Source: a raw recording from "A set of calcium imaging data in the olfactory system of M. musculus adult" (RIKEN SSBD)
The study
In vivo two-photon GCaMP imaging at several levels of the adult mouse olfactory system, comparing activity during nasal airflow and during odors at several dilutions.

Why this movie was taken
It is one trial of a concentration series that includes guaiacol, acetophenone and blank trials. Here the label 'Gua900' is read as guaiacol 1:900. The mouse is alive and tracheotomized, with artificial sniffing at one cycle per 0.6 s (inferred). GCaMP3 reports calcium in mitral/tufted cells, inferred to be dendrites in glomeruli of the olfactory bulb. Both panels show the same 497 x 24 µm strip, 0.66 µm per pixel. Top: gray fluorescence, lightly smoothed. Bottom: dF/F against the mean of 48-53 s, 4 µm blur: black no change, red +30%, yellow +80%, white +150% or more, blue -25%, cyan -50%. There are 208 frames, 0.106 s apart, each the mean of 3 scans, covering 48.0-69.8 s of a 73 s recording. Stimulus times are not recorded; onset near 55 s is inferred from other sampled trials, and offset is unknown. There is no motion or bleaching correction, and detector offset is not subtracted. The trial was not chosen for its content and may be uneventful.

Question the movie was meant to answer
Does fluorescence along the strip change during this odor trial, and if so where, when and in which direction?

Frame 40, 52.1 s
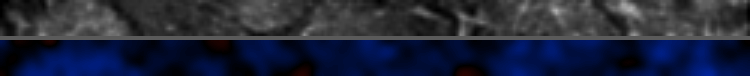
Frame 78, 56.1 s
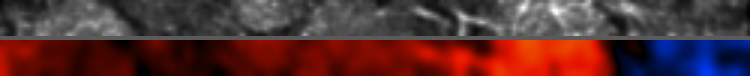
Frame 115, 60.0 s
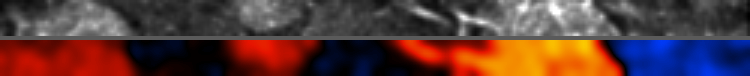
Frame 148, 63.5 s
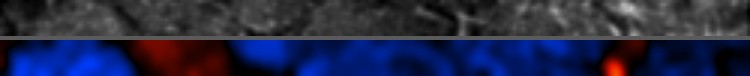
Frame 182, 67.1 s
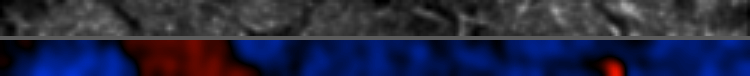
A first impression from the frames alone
The suppressed glomerulus leads its excited neighbour at both odor onset and offset, as direct loss of receptor drive would. Seen: this neuropil falls below baseline by 55.4 s, while the neighbouring tuft is still near baseline. It stays low at every sampled time to 61.7 s and is mostly restored by 62.3-62.8 s. The earlier notes put the loss at about 55.2 s and the recovery at 61.9 s, with the neighbour still about 20% up at that point, and say the loss is absent in the blank and present with acetophenone. Before odor this neuropil was among the first and largest contributors to the airflow swing. Inference: lateral inhibition from the neighbour should start after the neighbour and end with it, and it does neither. An alternative the notes do not name is that guaiacol lowers drive in the sensory neurons themselves, by antagonism or inverse agonism at a receptor with high basal or airflow-evoked activity. Removing an existing drive needs no build-up, so it could show before excitation crosses threshold. Fast inhibition from glomeruli outside the strip remains possible.

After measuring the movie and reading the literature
Suppressed glomerulus leads at odor onset, not offset
In one mouse, a patch of smell-center dendrites dims about one sniff before its neighbor brightens when an odor arrives, but it does not recover first when the odor leaves, and these timings cannot show whether the nose's own input fell or the brain inhibited it.

Decisive tests are missing: no sensory-terminal movie of this glomerulus, no GABA block, one blank, one mouse, and no raw three-scan data. The cause of the suppression is therefore untested. One part of the first reader's timing claim also came out against it.

What is seen. The far-end neuropil dims in the first odor sniff in all four odor movies, to plateaus of -27, -32, -28 and -15%, and in the single blank it rises instead. It is below the blank in that first sniff in four of four (z -2.5 to -3.8). Its dimming precedes the neighbouring tuft's excitation in four of four, by about half a second in guaiacol 1:900 and 2.4 s in guaiacol 1:8100. The neighbour's excitation cannot start it.

What failed. In guaiacol 1:900 the excited neighbour starts to fall at 61.37 s and the suppressed neuropil moves only at 61.80 s, with every template window tried; half-offsets coincide. The neighbour stays above baseline longer because it decays from +109% (inference).

What limits the receptor reading. In four of four odor movies another structure is excited in the same first sniff: a middle glomerulus with acetophenone, a sliver at the left edge with guaiacol. Frame orders are a single 0.106 s step, one way with guaiacol and the other with acetophenone, and the onset rule fires on some held-out baseline frames.

What limits the circuit reading. Other glomeruli dip at onset too, but the blank lowers them as well. Beyond the blank, that shared dip is established in acetophenone (two of two) and not in guaiacol (none of two). In guaiacol the loss is rather selective, which direct receptor action would also give.

Could processing produce it? Lateral shift is at most 0.2 pixel and there is little saturation or repeated-frame evidence. Noise correlation excludes heavy temporal smoothing. The three-scan average blurs timing by about 0.1 s, too little to create a half-second lead but enough to hide the order within a sniff. An excerpt of one narrow strip hides other glomeruli. Axial movement was not testable.

I put fast bulb inhibition at about 45% and receptor-level loss at 30-35%. The nearest paper opened, PMC8059884, already links mitral/tufted suppression with reduced glutamate and names receptor inhibition among causes; PMC8578712 shows glutamate block removes suppression, GABA-B block does not. What is left is the order of onset in one strip. The source paper was not accessible, and the record is silent.

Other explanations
1. Loss of sensory drive at the receptor (antagonism or inverse agonism), about 35%. For: first-sniff onset in 4 of 4; reduced sniff swing (0.13 to 0.05); larger with stronger guaiacol (-15% to -27%); in guaiacol the loss beyond blank is selective for this end of the strip; PMC8059884 finds suppressive mitral/tufted calcium very rarely with excitatory glutamate. Against or neutral: no offset lead; two odors do it; onset timing does not separate it from fast inhibition.
2. Lateral inhibition from the adjacent excited glomerulus, about 5% as the cause of onset. Against: neighbour excitation later in 4 of 4, by 2.4 s in Gua8100. It may add later.
3. Valve, flow or background-air change, about 12% as the main cause. For: the blank changes several glomeruli, lowering A and B by about 20%; in guaiacol 1:8100 the A and B loss equals the blank's (-24 and -16% versus -23 and -21%). Against here: this glomerulus rises in the blank and is lower than blank in 4 of 4.
4. Motion, focus, scatter or display artefact, about 3%: shift at most 0.2 px, opposite signs in blank and odor; axial shift untested.
5. For the offset claim only: decay of a large signal. The neighbour is still above baseline because it falls from +109% (inference; half-offsets equal).

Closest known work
Nearest opened: PMC8059884. Glutamate and calcium imaged together in mitral/tufted glomeruli; suppressive calcium very rarely occurs with excitatory glutamate, suppressive responses often co-occur with reduced glutamate, and receptor-level inhibition is named among causes. Same: glomerular suppression read as loss of drive. Left as new: only the sniff-by-sniff order of suppressed and excited glomeruli in this strip, and the opposite sign in the blank.
PMC8578712 (opened): suppression survives GABA-B block, removed by APV+NBQX. No onset/offset order in passages read.
PMC11908152 (opened): awake mitral/tufted glomeruli suppressed at low and excited at high concentration, which resembles A and B here; but their low-concentration loss here equals the blank, so the match is weak.
PMC7335155 (opened): mixture antagonism in sensory terminals and cell bodies; inhibitory responses more easily detected in glomeruli. Differs: sensory neurons, mainly mixtures.
PMC6597857 (opened): sniff-linked mitral/tufted suppression, including to clean air.
PMC13116878 (opened): basal and airflow-driven activity permits graded decreases.
Not opened: Inagaki et al. 2020 Cell Reports (reference lists); Xu et al. 2020, PMC7443284 (unavailable); Economo et al. 2016 (attempted id unavailable).

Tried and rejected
Offset lead rejected in Gua900. Adjacent glomerulus as cause of onset rejected. Lateral image motion rejected. My own first reading, that the onset dip is shared by many glomeruli in every odor, was narrowed: after comparison with the blank it holds for A and B with acetophenone (2 of 2 movies) but not guaiacol (0 of 2). The 3 SD rule's zero false positives were in-sample; held out it fires in some ROIs, so one-frame orders were dropped. Half-plateau onsets were not the main measure because early dips bias them. A first noise-correlation test in a check left the mean in and is void; it was redone with a control in a check. A check failed on syntax. Blank null uses one trial, so a check z values do not include trial-to-trial variation.

